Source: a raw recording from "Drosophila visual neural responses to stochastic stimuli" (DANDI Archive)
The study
The authors image neurons of the motion-detection circuit in the optic lobe of living fruit flies during visual stimulation. They alter ion channel expression in single cell types to ask how the timing of excitatory and inhibitory inputs sets the speed tuning of motion detection.

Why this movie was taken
It is one recording of many, collected to compare visual responses between control flies and flies with altered channels. This female overexpresses the potassium channel slowpoke in Mi1, an excitatory medulla input to the direction-selective T4 cells. Mi1 neurons carry GCaMP6f (brighter when calcium rises), imaged by two-photon at 930 nm. One grey fluorescence panel, enlarged 2x; scale not recorded. The clip is an excerpt (raw frames 9413-10192 of 11576), 0 to 59.69 s in 195 frames, each averaging 4 raw frames (about 0.31 s), so faster changes are blurred. Times assume 13 Hz; a series header says 3 Hz, taken to be an error. Stimulus content and times are not stored. Stored frames appear already motion-corrected, which can leave black margins and jumps; stripes or uniform flicker are probably stray stimulus light. 1 px smoothing, fixed contrast, no bleaching correction. The clip was not chosen for its content and may be uneventful.

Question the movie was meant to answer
Does GCaMP6f fluorescence in Mi1 neurons change during the session, and if so where, when and how synchronously?

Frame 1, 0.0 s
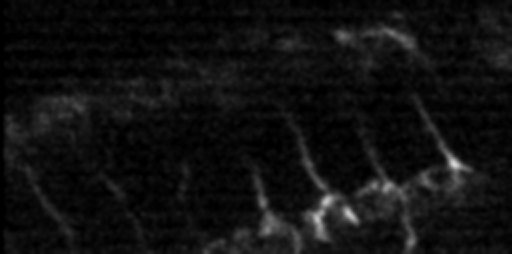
Mi1 neurons are columnar cells of the medulla, roughly one per visual column, so neighbouring cells report neighbouring points in space. From other work, the lamina neuron L1 releases glutamate, which inhibits Mi1. Light hyperpolarises L1, so a brightness increase relieves that inhibition and Mi1 depolarises, although Mi1 keeps its light responses when it alone loses the GluClα receptor, and GABA receptors in the circuit also contribute [PMC6845231]. Calcium entry then drives release onto T4 dendrites in layer M10, where Mi1 is probably cholinergic [PMC5435463], and GCaMP6f reports that calcium. Mi1 typically arborises in M1, M5 and M9/10. Slowpoke is a calcium-activated (BK) potassium channel; extra copies would be expected to hasten repolarisation and shorten Mi1 responses, altering the excitation T4 compares with its inhibitory inputs. One recording cannot test that without a control.

Here several Mi1 neurites run roughly parallel, one per column, and a few enter bright, branched arbors in a shared layer. Processes continuing beyond some of these arbors suggest an intermediate layer, perhaps M5, with the fainter arc at the other end of the neurites belonging to another layer. The arbors outshine the thin shafts, and the columns differ in brightness, but membrane density, expression and how much of each cell lies in the optical plane could explain both. A single frame therefore gives a starting level, not evidence of activity.

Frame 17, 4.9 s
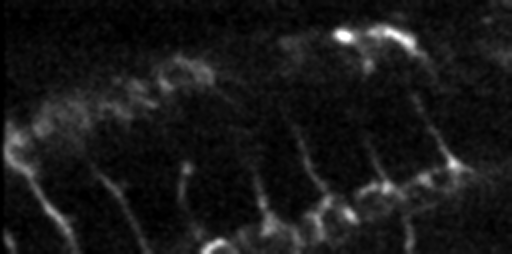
Mi1 neurons are not rising and falling together: one set of columns hands over to another within this interval. The third cell in from the outermost, in the presumed intermediate layer, nearly doubles its signal along both shaft and arbor by 2.8 s, with smaller gains in its neighbours. Between 3.4 and 3.7 s it loses almost half of that, and by 4.9 s it is below its starting level. The opposite terminals go the other way. They begin to climb at 2.8 s, dip for one sample at 3.7 s, and reach nearly four times their starting level by 4.9 s. The far-row neurites, the short swollen-tipped process and the arbor beside it rise about two- to fourfold over the same time.

Stray-light stripes fade between 2.5 and 3.7 s, just as the handover occurs, so the stimulus probably changed, though its content is unknown. Stray light adding to the whole field would not produce opposite changes. Column-specific input could, since each Mi1 samples a different point in space. The shafts dim without widening, so blurring explains little of this, although a small shift out of the plane cannot be excluded.

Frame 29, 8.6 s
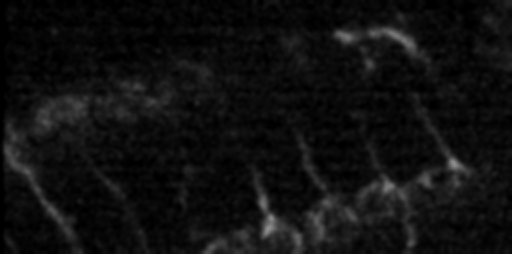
Mi1 neurons of the terminals, the faint layer and the far row hold the raised signal that began near 4 s for about another four seconds, then lose it together. On this plateau calcium probably fluctuates across many columns at once: it climbs to about 6.2 s, where intermediate-layer arbors and opposite terminals are bright together, dips by 7.1-7.4 s and partly recovers by 8.0 s. By 8.6 s the terminals have fallen to about 40% of their 8.0 s level and the far-row neurites to about 60%. A shared input could do this: dimming over many columns would let L1 release more glutamate and hyperpolarise Mi1, closing calcium channels. The stimulus is not recorded, but faint stripes return at 8.3 s, about 5 s after they faded.

Columns still differ. The short process with the swollen tip fades from its 6.2 s peak and barely shares the 8.0 s recovery, whereas the fourth cell, with its forked arbor, stays comparatively bright at 8.6 s. Uniform dimming cannot explain that. A calcium drop tied to a stimulus change is therefore plausible, not established, and says nothing specific about slowpoke.

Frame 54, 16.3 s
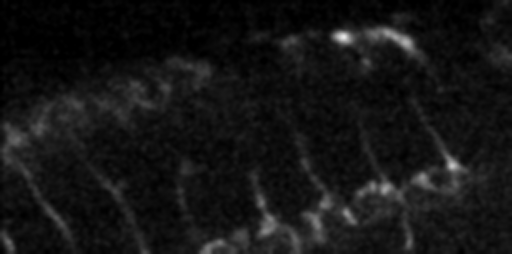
Mi1 neurons in the intermediate layer now take over, led by the fourth cell, whose forked arbor and shaft probably undergo a sustained calcium rise. Its signal doubles by 9.2 s, is highest at about 10.5 s, roughly three times its 8.6 s level in the shaft, and falls back only after 12 s. The outermost cell rises too, in bursts near 9.8-10.2 and 11.4 s, while the second and third cells gain less. The opposite terminals and far-row neurites stay low throughout. Because each Mi1 samples a different point, column-specific relief of inhibition could select one cell this way.

From about 13 s the roles reverse again: the forked arbor is back at its starting level by 13.2 s, and the terminals and far-row neurites climb and stay raised through 16.3 s. Stripes are mostly strong in the first part and mostly weak in the second, and the switch comes about 5 s after the last one. That regular handover suits changing visual input better than chance tissue movement. The short swollen-tipped process and the arbor it leads into flash together near 15.1-15.4 s and fade by 16.3 s, more than their neighbours, a good candidate for a transient in one column.

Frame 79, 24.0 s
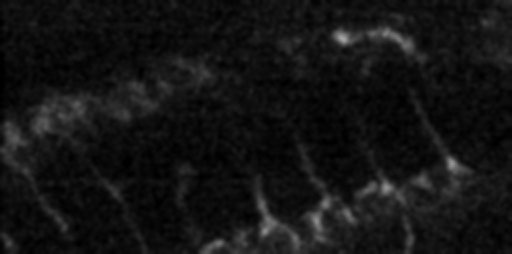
Mi1 neurons of the terminals, the far row and the short swollen-tipped process first reach a joint peak near 17.5 s, with a smaller rise in the intermediate-layer arbors. Shapes barely change and the gaps between cells stay dark, so neither refocusing nor added stray light explains this well. Shared visual input could. Most cells have dimmed by 18.8 s, the far row more slowly.

The outermost cell then takes over. It flares along shaft and arbor from 19.4 s to a peak at 20.0-20.3 s, about 2.5 times its 18.8 s level, halves by 20.9 s, and flares again at 22.2 s. At this second flare its inner neighbour joins, reaching its own maximum of the interval, whereas the third and fourth cells change little. The terminals and far-row neurites sink to a low near 21-22.5 s. The outermost shaft brightens without widening, so the flares are poorly explained by sharper focus, and two peaks in one cell suggest repeated depolarisation.

From about 23 s the outermost cell and its neighbour dim and the terminals start to recover. Stripes, weak before about 18.5 s, were strong during the flares and weaken again here. Handovers have thus come close to 5 s apart, which suggests alternating stimulus epochs rather than tilt.

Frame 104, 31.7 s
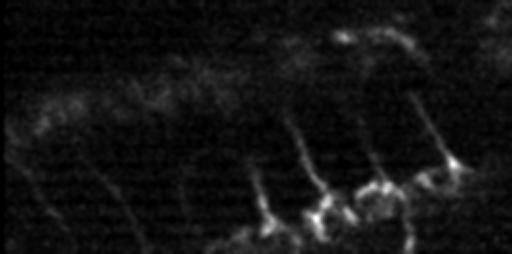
Mi1 neurons of the terminals brighten first, in pulses at 24.3 and 25.5 s, while the outermost cells are dim. Then every region falls to a common low near 27.1-27.4 s, as a shared loss of input would produce. At 28.0 s nearly all regions rise together, and from there the layers part: terminals and far row sink again while intermediate-layer arbors climb.

The outermost cell flares along its shaft and ring of branches at 30.2-30.8 s, about as strongly as at 20.3 s. The third cell rises almost in parallel, peaking with it at 30.5-30.8 s, while the shaft of the cell between them barely changes. The outermost cell has lost about half its signal by 31.7 s, when the arbor of that inner neighbour, whose process continues beyond it, is at its brightest and the third cell is still high. Staggered peaks fit column-specific relief of inhibition, and a rise spanning several seconds suggests sustained or repeated depolarisation.

Stripes strengthen from about 28.6 s, near the start of the rise. Intermediate-layer columns have now been the brighter set in each stripe-strong period and the terminals in each stripe-weak one, so the handover is probably stimulus-timed, although the stripes do not reveal light polarity.

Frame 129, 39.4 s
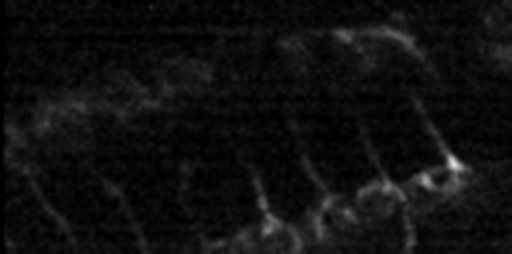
Mi1 neurons probably lose calcium across both layers first, since arbors and opposite terminals are dim together at 32.9 s. The terminals then flare from 33.5 s, reaching nearly four times that low by 34.2 s, while most arbors stay weak and the far row recovers only moderately. This comes as stripes weaken, about 5 s after the previous handover. The terminals keep pulsing on a raised level for the next four seconds.

At 38.2 s the terminals reach their brightest in this interval as arbors and shafts across several columns brighten too. Shapes have changed little since 36.9 s, so a shared calcium rise, perhaps through relief from L1 inhibition, is the better reading.

All of them, the outermost cell included, drop sharply by 38.5 s, the terminals by more than half in about 0.3 s. From 38.8 s the outermost cell rebounds above its 38.2 s level and is still comparatively bright at 39.4 s, while terminals and inner arbors continue to fall. Stripes are strong again from 38.8 s, so the exchange probably follows a stimulus change. GCaMP6f could fall this fast if calcium entry stopped, though brief brain movement could deepen a drop shared by every region. The rapid fall cannot be credited to slowpoke without controls.

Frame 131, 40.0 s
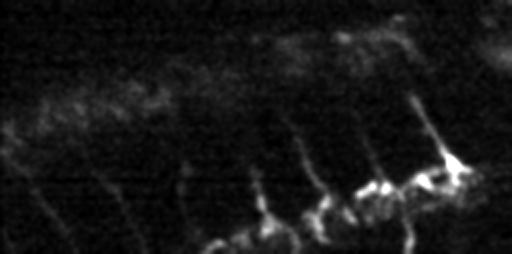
Mi1 neurons undergo a fast, largely shared calcium rise in the intermediate-layer arbors. The outermost cell, already brightest at 39.4 s, climbs through 39.7 s and by 40.0 s is intense in its shaft, the swelling at its base and its branches, almost three times brighter than 0.6 s earlier. The inner neighbour's arbor rises by the same factor from a lower level, the third cell's arbor more than doubles, and the forked arbor nearly doubles. Gaps between cells stay dark, so stray light cannot account for this. Relief from inhibition across several columns could, with Mi1 depolarising and calcium channels opening, and the speed suits GCaMP6f.

The opposite terminals do not share the rise and simply stay low, while haze beneath them and in the faint layer brightens, perhaps because Mi1 branches just out of focus are active too. In the outermost, third and fourth cells the shafts rise about as much as the arbors. The shaft of the inner neighbour gains only about a third while its arbor triples, so calcium entry may be concentrated in that arbor, unless more of the shaft lies out of the plane.

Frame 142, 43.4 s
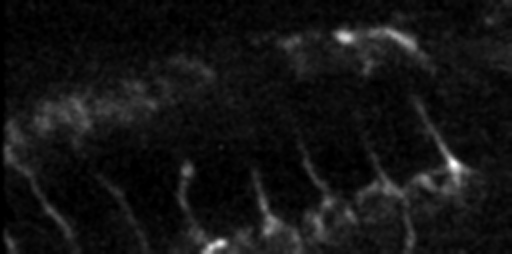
Mi1 neurons come off the shared calcium rise at different rates. The arbor of the outermost cell's inner neighbour loses about a third of its signal by 40.6 s and, after a brief partial recovery, about half by 41.2 s, a speed suiting GCaMP6f. The fourth cell's forked arbor is later: it goes on rising to 40.9 s, dims with the rest of the layer by 41.5 s and recovers at 41.8-42.2 s.

The outermost cell stays well above its neighbours until about 43 s apart from a sharp dip at 41.5 s shared across the intermediate layer, so its depolarisation is sustained or repeated. Meanwhile the terminals remain faint. From 43.1 s the exchange reverses: the outermost cell falls along shaft and branches to about half its 42.8 s level by 43.4 s, just as the opposite terminals nearly double. This is about 5 s after the previous handover, the interval seen before, and stripes are weak again. A stimulus change is therefore a better explanation than chance tilt.

The short swollen-tipped process and the arbor it leads into brighten together from 41.8 s to a sharp peak at 43.1 s, against their neighbours' decline. Far-row neurites only begin to return then, so this looks like an input specific to that column.

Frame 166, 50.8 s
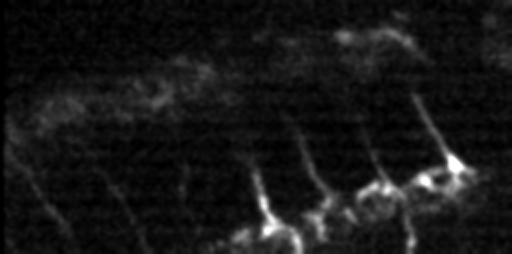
Mi1 neurons of the terminals and far row are the brighter set for the next five seconds, then the intermediate-layer arbors take over with another strong rise. The terminals pulse, with peaks at 44.9, 46.8-47.1 and 48.0 s, whereas the far-row neurites build up steadily and stay bright until 48.3 s, while the outermost cells remain weak. The far row then loses more than half its signal by 49.2 s, as stripes return from 48.0 s. Nearly all columns are dim at 49.5 s, but by 50.8 s the outermost cell, its inner neighbour and the fourth cell's forked arbor flare, the outermost and fourth cells by about two and a half times.

The outermost cell's branch ring was already visible at 48.3 and 49.5 s with much the same shape, and the terminals change little during the flare, so refocusing explains it poorly; relief from inhibition in these columns could. The third cell rises much less, and the far row stays faint, so the response is regional. Stripes span both drop and rise, so they reveal no light polarity, but the handover again comes about 5 s after the last.

The swollen-tipped process and its arbor both peak at 44.9 s and decline together to 47.1 s while the far row brightens, favouring a column-specific transient.

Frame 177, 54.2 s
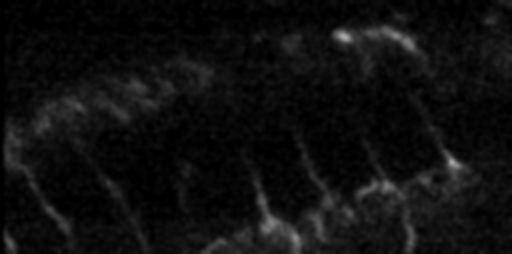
Mi1 neurons come off the shared rise, and calcium probably clears on different schedules in neighbouring columns. The outermost cell loses nearly half its signal by 51.1 s while its shaft and branch ring keep their shape, so defocus explains this drop poorly; closure of calcium channels followed by clearance would fit, and the speed suits GCaMP6f. Its inner neighbour and the forked arbor dip too, but rebound at 52.3-52.9 s to about the same level as at 50.8 s, slightly above it in the fourth cell's shaft, while the outermost cell reaches little more than half its peak. A second, column-specific input could drive this, and it shows that those two cells were still able to respond fully within two seconds.

The opposite terminals begin to rise at 52.9 s, when these arbors are still bright, and peak at 53.2 s as stray-light stripes fade. A stimulus change is likely here, about 5 s after the stripes returned.

By 54.2 s all the intermediate-layer arbors are dim and the outermost ring is barely visible, while the far-row neurites have about doubled from their 52.9 s low. The intermediate-layer columns thus hand over to the terminals and far row once more, as at the earlier stripe changes.

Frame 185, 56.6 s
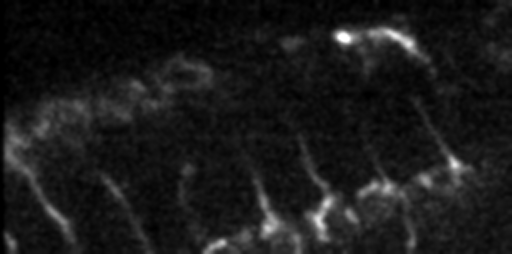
Mi1 neurons of the terminals and far row are again the brighter set, and probably undergo two calcium rises close together. From a low at 54.5 s, the terminals and far-row neurites climb strongly to 55.4 s, with smaller gains in the first three intermediate-layer cells. The forked arbor of the fourth cell has its own timing: it peaks at 54.8 s and is already falling by 55.4 s. Relief from inhibition across many columns could drive the shared part. Terminals and arbors then fall, lowest at 56.0 s, while the far-row neurites hold nearly all their signal, so those columns receive a more sustained drive.

From 56.0 to 56.6 s most regions recover. The terminals nearly triple, the third and fourth cells more than double, and the arbor beside the swollen-tipped process triples, all within 0.6 s. The third cell's outer neighbour, whose process continues beyond the arbor, gains only about a third and lags, and the outermost cell rises modestly, well short of its 50.8 s flare. The rise is therefore shared by many columns but weak at one edge of the row, where cells presumably view another part of the scene.

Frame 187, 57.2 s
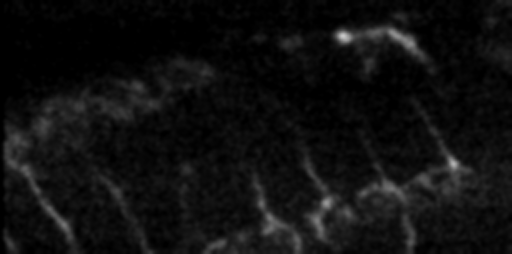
Mi1 neurons probably lose calcium together across both layers, in a fall that comes late and fast. Until 56.9 s the terminals and most arbors hold their signal, and the outermost cell even gains slightly in its branches. By 57.2 s the terminals, the intermediate-layer arbors and the swollen-tipped process have all lost roughly a third to two fifths of their signal. Renewed inhibition over many columns could close Mi1 calcium channels this way, and a drop within about 0.3 s is quick but possible for GCaMP6f. The gaps between cells had already darkened by 56.9 s while the cells stayed bright, so loss of stray light explains little of it.

The fall is uneven. The arbors of the third and fourth cells lose about 40%, ending the rise they shared with the terminals, whereas the process continuing beyond the inner neighbour's arbor and the nearest-edge far-row neurite fade little. Arbors may clear more calcium than shafts, or the far-row columns may keep their input, as they did at 56.0 s. A brief movement of the brain could add to a drop this widespread but would have to spare the far row.

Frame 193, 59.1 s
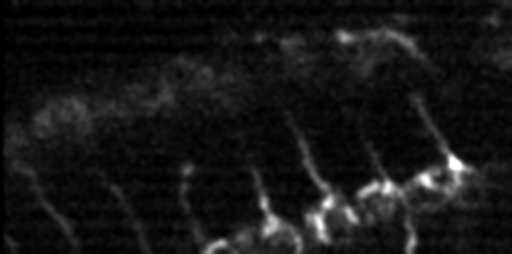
Mi1 neurons undergo two calcium rises, the first shared across layers and the second concentrated in the intermediate-layer arbors. After a little more dimming to 57.5 s, the terminals and several arbors brighten together by 57.8 s, most clearly in the arbor of the outermost cell's inner neighbour. Relief from inhibition over many columns could drive this. The arbors sag by 58.5 s, then flare at 58.8 s and climb further by 59.1 s. Now the outermost cell, its inner neighbour, the third cell and the short swollen-tipped process all rise strongly, with the outermost cell brightest at its basal swelling and branches, and the fourth cell less.

The outermost cell's branch ring already had much the same shape at 58.2 s, so refocusing explains the flare poorly. The terminals and far-row neurites fade at the same time, the far row to less than half its 58.2 s level. Stripes strengthen abruptly at 58.8 s, together with the flare and about 5 s after they last faded, so this handover too probably follows a stimulus change; the dark gaps show that stray light itself adds little. The process beyond the inner neighbour's arbor brightens somewhat less than the arbor, consistent with stronger calcium entry in the arbor.

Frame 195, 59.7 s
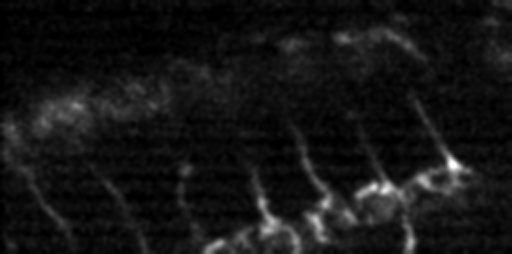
Mi1 neurons come off the 59.1 s flare unevenly, and calcium probably clears fastest in the outermost and third cells. Their branches lose about a fifth to a quarter of their signal by 59.4 s and about 30% by 59.7 s, while the outermost cell's basal swelling falls slightly less. The cell between them dips only slightly and recovers, with the process beyond its arbor still brightening, and the fourth cell holds steady. Return of inhibition to some columns before others could produce this, at a speed that suits GCaMP6f.

The opposite terminals go on fading, while the faint layer and far-row neurites brighten a little. Signals are thus diverging between neighbouring columns, as in earlier stripe-strong periods, rather than falling together.

The clip ends about a second into another such period. Handovers between the intermediate-layer columns and the terminal and far-row columns have come about every 5 s, in step with the stray-light stripes. Visual stimulation is therefore the likeliest timer of the slow changes, although what the fly saw, and any effect of slowpoke, cannot be told from this recording alone.

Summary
Mi1 neurons carry brightness increases, one cell per visual column, to T4 dendrites. From other work, light hyperpolarises L1, which releases less inhibitory glutamate; Mi1 then depolarises, calcium enters and acetylcholine is released, with GABA receptors also contributing [PMC6845231]. Here GCaMP6f signals rose and fell repeatedly, with no lasting overall trend. Two sets of columns alternated, switching close to every 5 s from about 3.4 s. Opposite terminals and far-row neurites were bright at about 4-8, 14-18, 34-38, 44-48 and 54-58 s, and weakly so at 24-26 s. In the intervening periods arbors in the presumed M5 layer led, a different mix each time: the third cell at 2.8 s, the fourth at 10.5 s, the outermost at 20.3 s and 30.8 s (with the third), the outermost and second at 40.0 s, the outermost, second and fourth at 50.8 s, and most of them at 59.1 s. Stray-light stripes were strong in these periods and weak in the others, so alternating visual stimuli probably set the timing. Slowpoke cannot be credited with any of this.

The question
Yes for whether, where and when; only partly for why. Signals change throughout, in arbors, shafts and terminals. Synchrony depends on the period. When stripes are weak, the intermediate-layer arbors rise and fall together (pairwise correlations 0.64-0.85); when stripes are strong they differ more (0.19-0.62). Examples are 31.7 s, when the outermost cell is falling as its inner neighbour peaks, and 52.6 s, when the fourth cell regains its 50.8 s level but the outermost does not. Brief rises and falls shared by most regions, such as the rise at 38.2 s and the fall by 38.5 s, ride on the slower alternation. Shafts and terminals brighten and dim up to threefold without changing width, which argues against blurring as the main cause, though small stimulus-locked movements of the brain out of the plane remain possible. A control fly's Mi1 signal also alternates every 5 s, so the alternation needs no slowpoke overexpression. Stimulus content, light polarity and any slowpoke effect remain unknown.

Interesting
1. The outermost cell flares at about 20.3, 30.8, 40.0, 50.8 and 59.1 s, close to every 10 s on the assumed clock, and the terminals and far row follow the same period in antiphase. Stripes share it. Stimulus epochs are the likeliest cause; stimulus-locked brain movement is the main alternative. Confidence is high for the timing, moderate for the cause. Test: align the whole session to stimulus onsets and repeat in darkness or with a red structural marker.

2. Intermediate-layer columns act together in stripe-weak periods and more separately in stripe-strong ones. The stripe-strong stimulus may vary across space, giving each column its own input, and the other may be more uniform. Confidence is moderate for the difference, low for its cause. Test: map receptive fields, then compare uniform flicker with spatial noise.

3. At 40.0 s the inner neighbour's arbor triples while its shaft gains about a third; in the outermost cell both rise almost threefold. Calcium may be regulated separately in different compartments, or part of that shaft may lie out of the plane. Confidence is low. Test: volumetric imaging with co-expressed tdTomato.

